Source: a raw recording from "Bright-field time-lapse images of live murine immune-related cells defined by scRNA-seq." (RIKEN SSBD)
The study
The depositors filmed single live mouse cells without labels, isolated each with an automated cell picker, and profiled it by single-cell RNA sequencing, which gave its type. One set covers three cell lines (T cell, leukemia, hematopoietic progenitor); the other covers primary blood CD4+ T, CD8+ T and B cells.

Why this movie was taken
It is one of many recordings in a collection pairing a cell's label-free appearance over time with its sequencing-defined type. This cell was typed as the leukemia line; the three lines appear to have been imaged as a mixture (inferred from the file name). Greyscale transmitted light, Nikon Ti2-E, 20x objective, one focal plane; brightness is optical contrast and depends on focus, not a reporter. 30 frames, 1 min apart, 0 to 29 min. The field is a 32 x 32 µm crop, enlarged 4x to 0.08 µm per pixel, with fixed contrast and no frames dropped or averaged. The crop appears re-centred on the cell in each frame (inferred), so travel cannot be measured. No treatment or stimulus is recorded; medium, temperature and substrate are unknown. It was not selected for any event and may be uneventful.

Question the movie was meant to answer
What do the outline, size and internal texture of this live, unlabelled cell look like over 29 min, and do they change?

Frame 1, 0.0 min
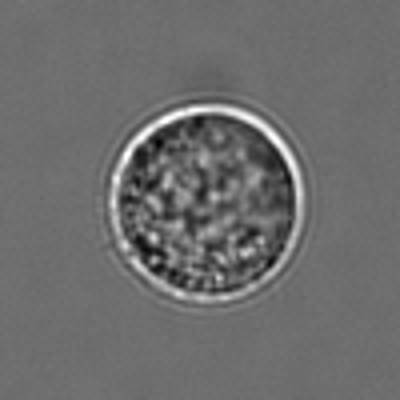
This is a single mouse leukemia cell, later typed by RNA sequencing, that is rounded up rather than spread on a substrate. In rounded cells of other types a contractile actin-myosin cortex under the plasma membrane works with osmotic pressure to keep the body round, and in leukemia cells a large nucleus typically leaves only a thin shell of cytoplasm packed with mitochondria, vesicles and granules. Whether roundness is usual for this line is not recorded. Cortical weakening or local contraction would produce blebs or protrusions, division would elongate and pinch the cell, and death would shrink or swell it and coarsen its contents. With no label or recorded stimulus, the recording asks whether outline, size and texture hold steady over half an hour.

At the start the cell is a nearly perfect sphere about 15 µm across, with an unbroken margin and no bleb, uropod or furrow, which fits uniform cortical tension and an intact membrane. Small, high-contrast organelles crowd a crescent along one side of the periphery, while the centre and opposite side look softer and mottled. The nucleus probably occupies that softer region and pushes organelles aside, but no nuclear envelope is resolved. Roundness alone cannot separate a resting cell from one rounded for mitosis; no metaphase plate is evident.

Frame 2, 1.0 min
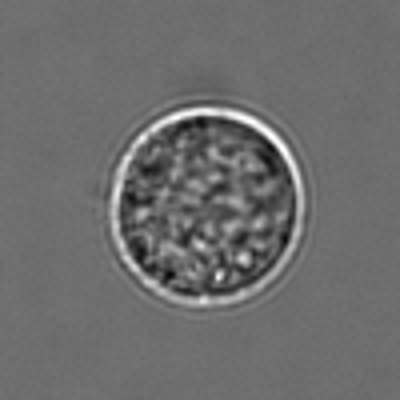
The cell keeps its outer shape while its contents rearrange. The margin is still an unbroken circle about 15 µm across, so cortical tension and cell volume look balanced, with no bleb, furrow or swelling. Inside, most of the organelle pattern of a minute ago cannot be matched point for point. The fine, crowded granules along one edge have become less distinct and the mottling is more even, although a few compact, highly refractile bodies, probably vesicles or lipid droplets, still lie in that same part of the periphery.

Mitochondria and vesicles in living cells are carried along microtubules and jostled by actin-myosin activity, and can move micrometres in a minute, so this turnover is plausible in an active cytoplasm. A loosely held sphere could also roll, or shift slightly in focus, bringing different organelles into view; one-minute sampling cannot separate these. The softer region I tentatively assigned to the nucleus is now less clearly set apart, which weakens that placement.

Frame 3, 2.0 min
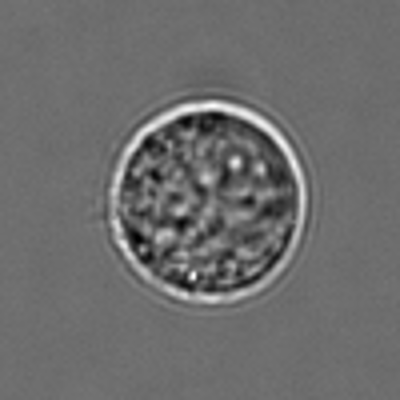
The leukemia cell keeps its volume and tension while its organelles continue to change place. Its diameter is still about 15-16 µm and its margin unbroken; a faint flattening of one arc of the rim is too slight to call a cortical contraction.

Inside, two compact refractile bodies, probably vesicles or lipid droplets, now stand out in the half of the cell opposite the earlier cluster, where none was distinct a minute ago. In that cluster's part of the periphery one bright body remains. If it is the same one, it has shifted about 2 µm (some 20°) along the edge, while its former neighbour can no longer be identified. The mottled texture through the rest of the cell fits the previous minute best after a turn of only about 7° in the same sense, so a modest turn of the cell or its contents probably contributes. That turn is too small to explain the body's whole shift or the new bodies. Independent organelle transport, rolling out of the plane, a focus shift or mistaken identity could supply the rest. No nuclear boundary or chromosome plate is resolved.

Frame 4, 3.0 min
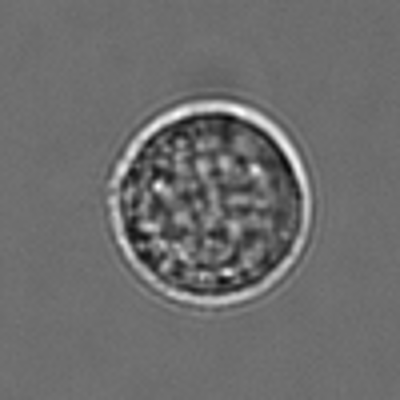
The leukemia cell keeps its volume and rounded shape while its organelles rearrange unevenly or pass through the focal plane. Of the two refractile bodies that appeared a minute ago, the one nearer the margin is probably still there, within about 0.6 µm of its old place, while its partner has faded or become one of the softer spots beside it. The bright body near the opposite edge now lies about 2.5 µm back along the periphery, within half a micrometre of where one lay at 1 min. Either one organelle swung out and back, or two separate bodies near that margin are coming into view in turn, which needs less movement. Another compact body now stands out on the far side of the cell. With identities this uncertain, the uneven changes do not by themselves show motor transport; cytoplasmic jostling, rolling and focus change remain possible.

A short arc of the margin looks slightly uneven and angular, perhaps a small local change in cortical tension, but it is too slight to call a bleb.

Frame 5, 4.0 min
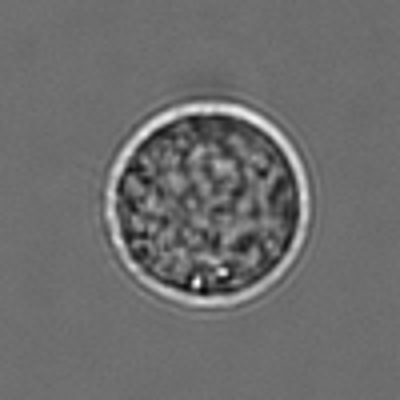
The leukemia cell holds its cortical tension and may have swollen slightly. Its outer edge has widened step by step from about 15.6 µm at the start to 16.2 µm now, which would mean roughly 10% more volume if the change is real; a small focus shift could move the apparent rim as much. The slightly angular arc of margin seen a minute ago is smooth again, so it was at most a brief cortical fluctuation and did not develop into a bleb.

Its organelles have changed place or depth once more. The two refractile bodies in the half of the cell away from the original cluster can no longer be found. The one near the opposite edge probably persists, within about half a micrometre, and a second now shines about 2 µm from it, close to the membrane, less than half a micrometre from where a bright body lay at 2 min. That fits two organelles that stay near this margin and come into view in turn. Loss of the two compact bodies elsewhere within a minute fits their leaving the focal plane better than dissolving, whether by transport or by the cell rolling; a roll about an axis near the persistent body could leave it in place. The mottled interior still shows no nuclear boundary or chromosome plate.

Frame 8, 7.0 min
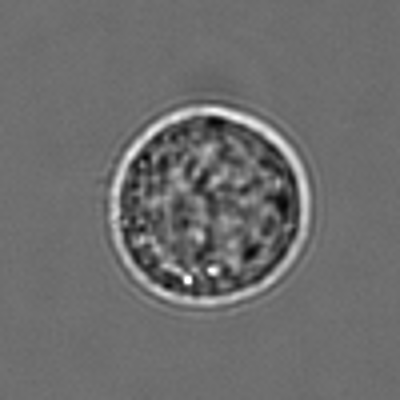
The leukemia cell's contents begin to rock together. Between 5 and 6 min the two refractile bodies near the margin, probably vesicles or lipid droplets, both turn about 5-6° around the cell, and by 7 min they turn roughly 7° and 14° the other way. The mottled texture through the rest of the cell turns about 8° with them in that last minute, so either the whole cell swings or much of its cytoplasm does; one plane cannot separate these. Local jostling is added to it, because the pair's separation widens from about 2.2 to 2.8 µm and then closes again. Both bodies end less than 1 µm from where they began, and their persistence argues against a large roll out of the plane unless its axis passes close to them. Two compact bodies on the opposite side appear at 5 min and are lost by 6 min, so movement in depth still matters.

By 7 min, fine granules again crowd one side of the periphery around a softer interior, so a central nucleus is plausible again, though still unresolved. Cell size is nearly unchanged at about 16 µm. One arc of the margin looks slightly flattened, possibly uneven cortical tension, but no bleb forms.

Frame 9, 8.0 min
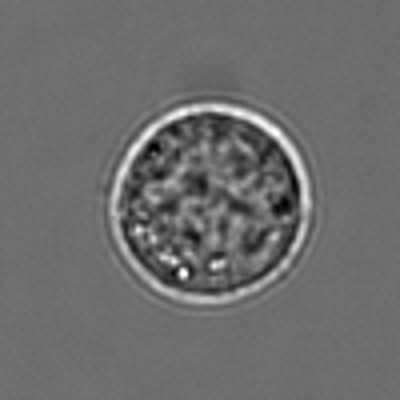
The leukemia cell holds its size at about 16 µm, and its contents go on turning in the same sense as a minute ago, by about 5-6°. One of the two persistent refractile bodies, probably vesicles or lipid droplets, slides about 0.6 µm along the margin. The smaller bodies strung along the neighbouring periphery shift the same way by a similar amount, and so does the mottled texture in the rest of the cell. Their distance from the margin hardly changes, so this is mostly a turn within the image plane, of the whole cell or of its cytoplasm. It is not rigid, because the second refractile body barely moves and the pair separates again from about 2.2 to 2.7 µm; local jostling or a difference in depth could hold it back.

The smaller bodies are now more distinct, whereas the fine granules further along that side have blurred, so the focal plane is probably cutting through different organelles. This again weakens the case for a central nucleus. The margin stays smooth, without blebbing.

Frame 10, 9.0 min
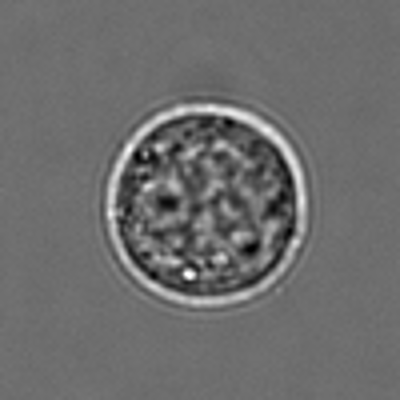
The leukemia cell holds its volume and rounded shape at about 16 µm, while its contents swing back after the last two minutes' turn. The more refractile body of the persistent pair stays sharp and has slid about 0.8 µm back along the margin. Its partner has dimmed and moved about 1 µm in the same rotational sense, partly inward, leaving them about 2.9 µm apart. The texture elsewhere turns back more weakly, by about 3°, so part of the pair's movement is local and the rest is a shared rocking of the cell or its cytoplasm.

The smaller vesicle-like bodies beside them have mostly faded, while fine granules have sharpened further round the same side and two compact, low-brightness patches now stand out deeper inside. Such patches could be vacuoles or organelles lying off focus. So much change around one persistent body suggests that tilt or focus is sampling different layers, with organelle movement probably adding to it. The rim shows a tiny irregularity on one side, too small to call a bleb, and no nuclear boundary is resolved.

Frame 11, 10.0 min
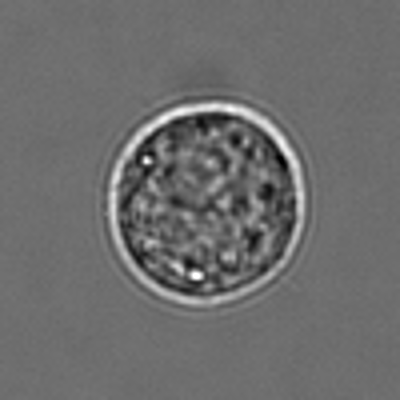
The leukemia cell keeps its volume and cortical tension, still about 16 µm across, while its contents appear to turn together by a few degrees. The persistent refractile body has slid about half a micrometre along the margin. Its dim partner, now a soft pale patch, has moved roughly 0.7 µm the same way. Other recognisable bodies around the periphery seem to shift in the same rotational sense, though unequally, which fits a slight turn of the whole cell or a circulating cytoplasm better than separate motor-driven trips.

A third of the way round the cell, a small ringed spot has become a bright compact body almost in place, so an existing vesicle or lipid droplet probably came into focus. One of the two deeper patches has disappeared, so depth also changed. A smoother, roughly 5 µm area off centre could be part of the nucleus, but no envelope is resolved. The rim's tiny irregularity is gone without blebbing.

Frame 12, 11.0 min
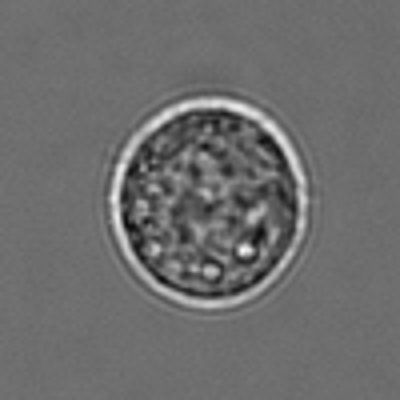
The leukemia cell's marginal organelles now move as a group, which strengthens the case for a slight roll or collective cytoplasmic flow. The persistent refractile body and its soft partner, probably vesicles or lipid droplets, have apparently both slid about 1.0-1.2 µm in the same direction, about 9° and 14° around the cell, keeping their spacing near 3 µm. The texture elsewhere turns the same way, but only about 6°. The two bodies have also traded appearance: the partner is now the more refractile, while the persistent body has become a paler, ringed spot. A tilt that changes their depths could explain both effects better than separate motor-driven trips. A small neighbour seems to follow them, but a dark patch nearby shifts less, so rigid rotation does not account for everything.

The compact body that brightened a third of the way round a minute ago has faded to at most a small spot, again consistent with a depth change. The smoother off-centre area is mottled too, which weakens its possible nuclear identity. The cell remains about 16 µm across; its outline is slightly oval, about 7% longer than wide, without a bleb or furrow.

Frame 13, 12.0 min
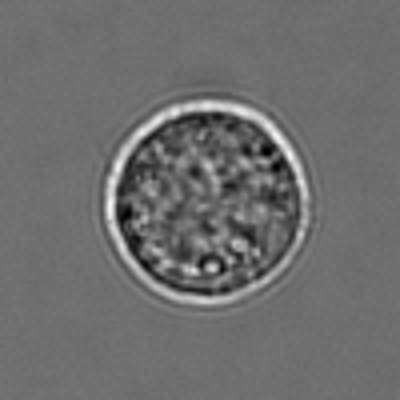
The leukemia cell's group movement slows and its outline rounds up. The persistent refractile body, probably a vesicle or lipid droplet, has moved only about 0.3 µm, and its partner roughly 0.6 µm inward, still nearly 3 µm apart, compared with about 1.1 µm for both a minute ago. The texture elsewhere does not turn measurably. Whatever turned the cell or carried its cytoplasm was therefore intermittent rather than a steady flow.

The two bodies have traded appearance again: the persistent one has regained a compact centre inside a dark ring, while the partner has paled and small spots have emerged beside it. A small tilt back or a focus change could do this without either organelle altering its contents. The small neighbour on the other side has brightened in place, and dark patches near the opposite margin have become stronger, so depth is changing elsewhere too.

The slight oval shape has relaxed to a circle about 16 µm across, with one faintly flattened arc near the partner, so it was not early elongation for division. No nuclear boundary is resolved.

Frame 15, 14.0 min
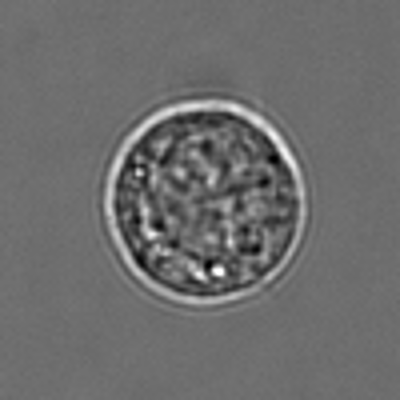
The leukemia cell's refractile body swings one way and then partly back, so the intermittent motion of earlier minutes looks more like rocking than steady circulation. What is probably the persistent body, a vesicle or lipid droplet, shifts about 1.4 µm (16°) by 13 min, then returns about 1.1 µm. Its identity at 13 min is uncertain, because the bright body then lies almost as close to the partner's earlier place. The texture in the rest of the cell turns only about 4° on the outward swing and a few degrees or less on the return, so most of this movement is local, by flow or drag on that side of the cytoplasm, with a small shared turn. During the return, a compact body newly visible a third of the way round moves 8-10° in the same rotational sense. The partner may have moved ahead at 13 min, but cannot be followed reliably.

By 14 min longer streaks, possibly mitochondria, line one side outside a softer interior. This modestly revives the idea of a nucleus there, but no envelope is resolved, and a dark central streak is too faint to call a chromosome plate. The cell stays about 16 µm across, without blebbing.

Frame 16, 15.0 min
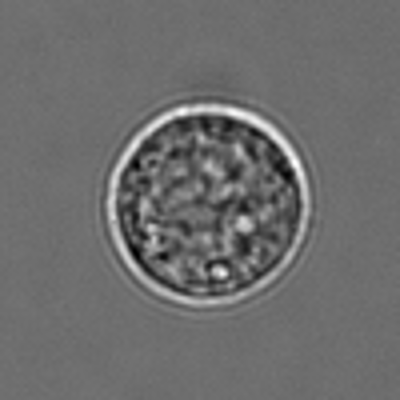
The leukemia cell holds its shape and its earlier rocking pauses, while its organelles keep moving in depth. The persistent refractile body, probably a vesicle or lipid droplet, stays within about 0.2 µm of its place relative to the margin. It now looks broader and softer inside a dark arc, which fits a small change of depth better than a change in its contents. Its small neighbour and the compact body a third of the way round have both faded.

A pale, rounded body about 1.3 µm across now stands out deeper in the cytoplasm, where only mottling lay before. It could be a vacuole or large vesicle brought into view by transport, slight tilt or focus; formation within a minute is possible but unsupported.

The dark central streak has gone, so it gives no evidence of a chromosome plate. The longer streaks along one side have broken into shorter patches, leaving the nucleus unplaced. The cell remains about 16 µm across, without a bleb or furrow.

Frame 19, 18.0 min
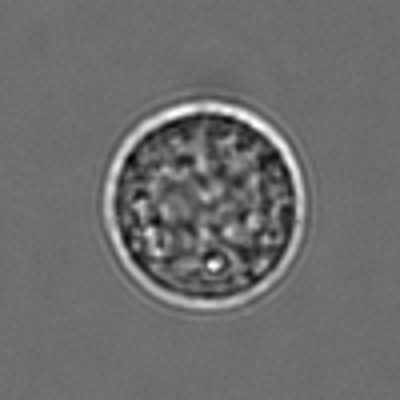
The leukemia cell anchors or confines one organelle while neighbouring contents turn over around it. The persistent refractile body, probably a vesicle or lipid droplet, drifts only about half a micrometre inward in three minutes and hardly moves around the periphery, so the earlier rocking has not resumed there. A dark patch near the margin a third of the way round shifts by roughly 1 µm, so the contents are not turning as one rigid body.

The deeper pale body, a possible vacuole, becomes a small spot inside concentric rings at 16 min and cannot be identified at 17 min. Such rings fit defocus, so it probably changed depth rather than dissolving. Soft bodies near its old position at 18 min may include it, but their identity is uncertain.

A cluster of granules stays along one side as its individual members change, and the softer area beside it could be nucleus, without a resolved envelope. The cell remains about 16 µm across, perhaps faintly oval, with no bleb or furrow.

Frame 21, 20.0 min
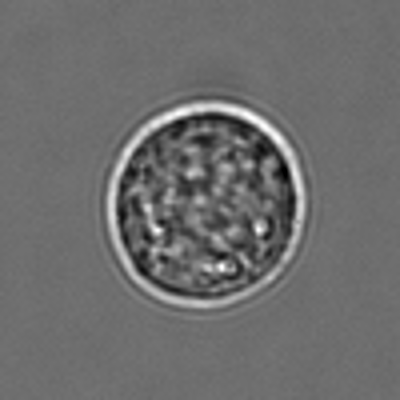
The leukemia cell keeps its persistent refractile body, probably a vesicle or lipid droplet, in the same marginal region while other organelles gather or come into focus beside it. A smaller body appears about 1.3 µm away at 19 min and stays at nearly that spacing as both shift half a micrometre or so along the margin by 20 min. A ringed patch then also shows on the persistent body's other side, which makes its identity harder to follow. The bodies may share a crowded or cytoskeleton-bound pocket; fusion or physical attachment is not shown. The texture elsewhere turns about 3-4° in the same sense as the persistent body by 20 min, a small shared turn after several quiet minutes.

About a quarter of the way round, a soft body sharpens and moves roughly half a micrometre, then only 0.3-0.4 µm. Its path opposes that rotational sense, so in-plane rotation alone cannot explain both; local transport, tilt or flow could. Across the cell, part of the granule cluster now resembles a 2 µm streak, perhaps a mitochondrion or aligned vesicles.

The rim looks slightly angular at 19 min, and the outline is about 5% longer than wide at both times. At about 16 µm across, the cell shows no bleb, furrow or resolved nucleus.

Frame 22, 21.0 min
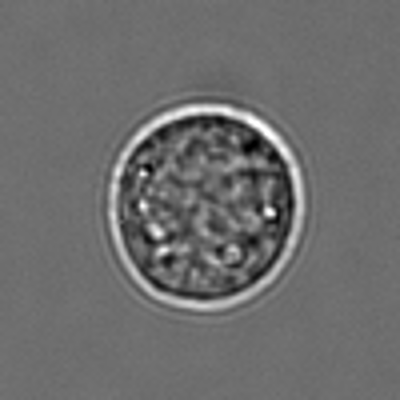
The leukemia cell's organelles on one side sweep round together while the rest of its contents hardly turn. What is probably the persistent refractile body now appears as a paler ring about 1.4 µm or more from its last place, and the soft body nearer the adjacent side has sharpened and travelled about 1.6 µm in the same rotational sense. Both move roughly 15-19° around the cell, but the texture elsewhere turns only about 4-5°, and two bright bodies across the cell stay almost where the ends of the 2 µm streak were. Local cytoplasmic flow, or a tilt out of the plane, therefore fits better than a turn of the whole cell; the ring suggests a change of depth. Because two ringed or bright candidates lay side by side a minute ago, the persistent body's identity is less secure. The smaller companion is no longer distinct, so their shared pocket remains unproven.

Across the cell, the streak has resolved into separate spots within a string of four bright bodies, which favours aligned vesicles over one mitochondrion. Mottling has softened over much of the middle, though no nuclear envelope is resolved. The cell stays about 16 µm across and slightly oval, without a bleb or furrow.

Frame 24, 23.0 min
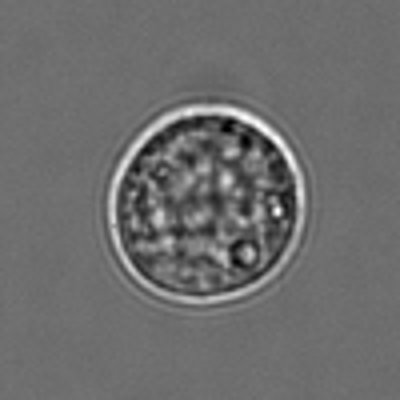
The leukemia cell's contents make one more small shared movement and then largely stop, continuing the intermittent rocking. By 22 min the persistent refractile body and the compact body nearer the adjacent side have shifted about 0.9 and 0.7 µm in nearly the same direction, and by 23 min each has moved only about 0.2 µm more. Their spacing stays near 4.4 µm. The compact body moved mostly outward toward the margin, so a slight roll out of the plane, or local flow, fits better than turning within it.

Across the cell, the string of bright bodies breaks up by 22 min, with only one member plausibly traceable, so it was not a stable in-plane array. The persistent body is now a pale centre inside a dark ring about 2 µm across. Since its rings have come and gone, depth change is likelier than vacuole growth.

The cell remains about 16 µm across, perhaps faintly oval, without a bleb, furrow or resolved nucleus.

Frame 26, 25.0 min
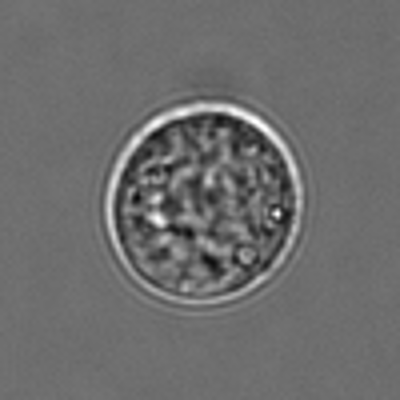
The leukemia cell's contents rock one way and back again, so the pause at 23 min was brief. The persistent refractile body and the compact body nearer the adjacent side, probably vesicles or lipid droplets, turn about 3° and 6° (0.3-0.6 µm) by 24 min. Both then reverse, by about 5° and 9°, and their spacing is again about 4.2 µm. The mottled texture in the rest of the cell turns with them, about 4° one way and then 8° back, and a ringed spot across the cell shifts in the same sense at 24 min. This favours whole-cell rocking or collective flow over separate trips along microtubules.

Depth changes too: that spot brightens and is lost by 25 min, when two bright bodies stand out nearby where there were soft patches. A small spot about 1.4 µm from the persistent body at 24 min is not seen at 25 min.

Curved streaks now cross the cell's middle, possibly mitochondria or out-of-focus texture, with no resolved nucleus or chromosome plate. The cell stays about 16 µm across, one arc perhaps flatter, without blebbing.

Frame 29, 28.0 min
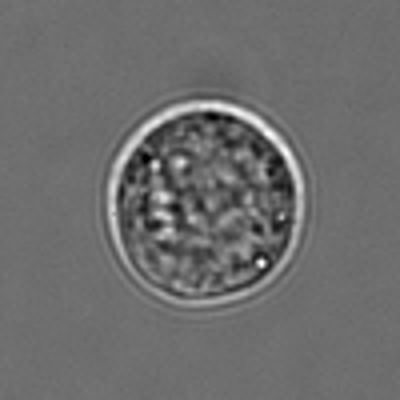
The leukemia cell's persistent refractile body, probably a vesicle or lipid droplet, travels from deeper cytoplasm toward the cortex, while the rest of the cytoplasm rocks a few degrees each way and does not move rigidly with it. It shifts about 1.4 µm over three minutes, mostly outward, and changes from a dark-ringed pale disc into a sharp, bright point by 27 min. An organelle on a slowly rolling shell would move outward and sharpen as it neared the focal plane, so this further supports depth change over vacuole growth. Outward transport combined with a focus shift could do the same. At 26 min a small spot again lies about 1.7 µm from it, much as at 24 min, and is gone by 27 min; a neighbour that drifts in and out of view is possible, but its identity is not shown.

The compact body nearer the adjacent side shifts about 0.6 µm at 26 min, mostly swings back by 27 min, then dims near the margin. Their spacing stays near 4 µm.

Across the cell, the bright bodies largely fade by 27 min, and a column of spots occupies that region at 28 min, without traceable identities. The earlier curved streaks have not persisted. The cell remains about 16 µm across, without a bleb, furrow or resolved nucleus.

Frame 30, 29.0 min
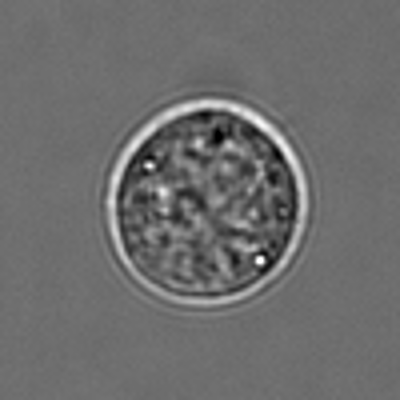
The leukemia cell ends the half hour with volume and cortical tension steady and its cytoplasm still rearranging. The persistent refractile body, probably a vesicle or lipid droplet, stays sharp and moves only about 0.2-0.3 µm, so its outward travel has paused near the cortex. The compact body nearer the adjacent side shifts about 0.4-0.5 µm and fades to a ringed spot, widening their spacing to about 4.4 µm. That fits local jostling or slight tilt better than rigid in-plane turning.

Across the cell, one spot has probably moved about half a micrometre outward and sharpened. Its neighbour is lost and the column below has broken up, so that was no stable array either. Short streaks now lie near the persistent body, possibly mitochondria.

Over 29 min the cell stays about 16 µm across and nearly round, though since about 16 min it has been some 4-5% longer than wide, without sustained blebbing, division or visible death. Its internal texture changes almost every minute, through organelle motion, rocking, rolling and focus that one plane cannot fully separate. The nucleus was never resolved.

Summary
The leukemia cell behaves like a pressurised sphere: a tense actin-myosin cortex, as known to round up detached cells of other types (PMC10165398), probably balances osmotic pressure while organelles move inside. It stays nearly round throughout. Its diameter at the middle of the bright rim is 15.0 µm at 0 min, 15.5 µm by 4 min, and 15.2-15.6 µm after that (outer edge 15.6, then about 16 µm), with brief flattening of the margin but no sustained bleb, furrow or visible death.

Its contents rearrange almost every minute, and much of that change is shared rocking. Refractile bodies, probably vesicles or lipid droplets, and the mottled texture away from them turn together by about 8° and 6° at 6-8 min, back by a few degrees a minute to 11 min, hardly at all from 15 to 19 min, and then one way and back by about 4° and 8° at 23-25 min. Some movements are local: the bodies on one side sweep 15-19° at 20-21 min while the rest turns about 5°. What is probably the same persistent body reaches the cortical region as a sharp point by 27-29 min. Organelles also appear and vanish, so depth change contributes. Whole-cell turning and cytoplasmic flow cannot be separated, and the nucleus is never resolved.

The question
The movie answers this clearly for outline and size and partly for texture. The outline is smooth and close to circular; it is about 7% longer than wide at 11 min, circular again at 12 min, and some 3-6% longer than wide from 16 min to the end. Size rises by about 0.5 µm between 0 and 4 min, then stays within about 0.4 µm, dipping at 22-25 min. Texture clearly changes: a crescent of crowded granules at 0 min gives way to two compact bright bodies by 7 min, a ringed body at 12 min, scattered clusters at 20 min and a few sharp points among short streaks at 29 min. Little of one minute's pattern survives three to five minutes later. One focal plane cannot show how much of this is real reorganisation. Roundness does not identify the leukemia line: another cell of the same type in this collection stays round, but a third spreads thin veils and drags a tail.

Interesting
1. The cell's contents rock rather than turn steadily. If its identity is right through 13 and 21 min, where it is uncertain, the persistent body travels roughly 60° around the periphery between 7 and 29 min. The texture elsewhere adds up to little net turn, roughly 10° or less, so the body mostly moves relative to its surroundings. Rocking: moderate to high confidence. Net drift of the body: low to moderate. Rotation of nucleus and lipid droplets together, probably with cytoplasmic streaming, is known in mouse embryonic stem cells before mitosis (PMC6922317); no mitosis is seen here. Fast 3D imaging with membrane and organelle labels, with and without myosin or dynein inhibition, would test it.

2. The persistent body alternates between point and dark-ringed disc. Depth change is likelier than vacuole growth (moderate confidence). Z-stacks would settle this, and neutral-lipid and lysosome dyes would identify it.

3. The early 0.5 µm increase in diameter, if real, implies roughly a 10% rise in volume within 4 min, perhaps osmotic adjustment or recovery from handling. Confidence is low, because focus can shift the apparent rim and about half of the increase is lost again by 22-25 min. Volume measurement by fluorescence exclusion, in several cells under controlled osmolarity, would test it.

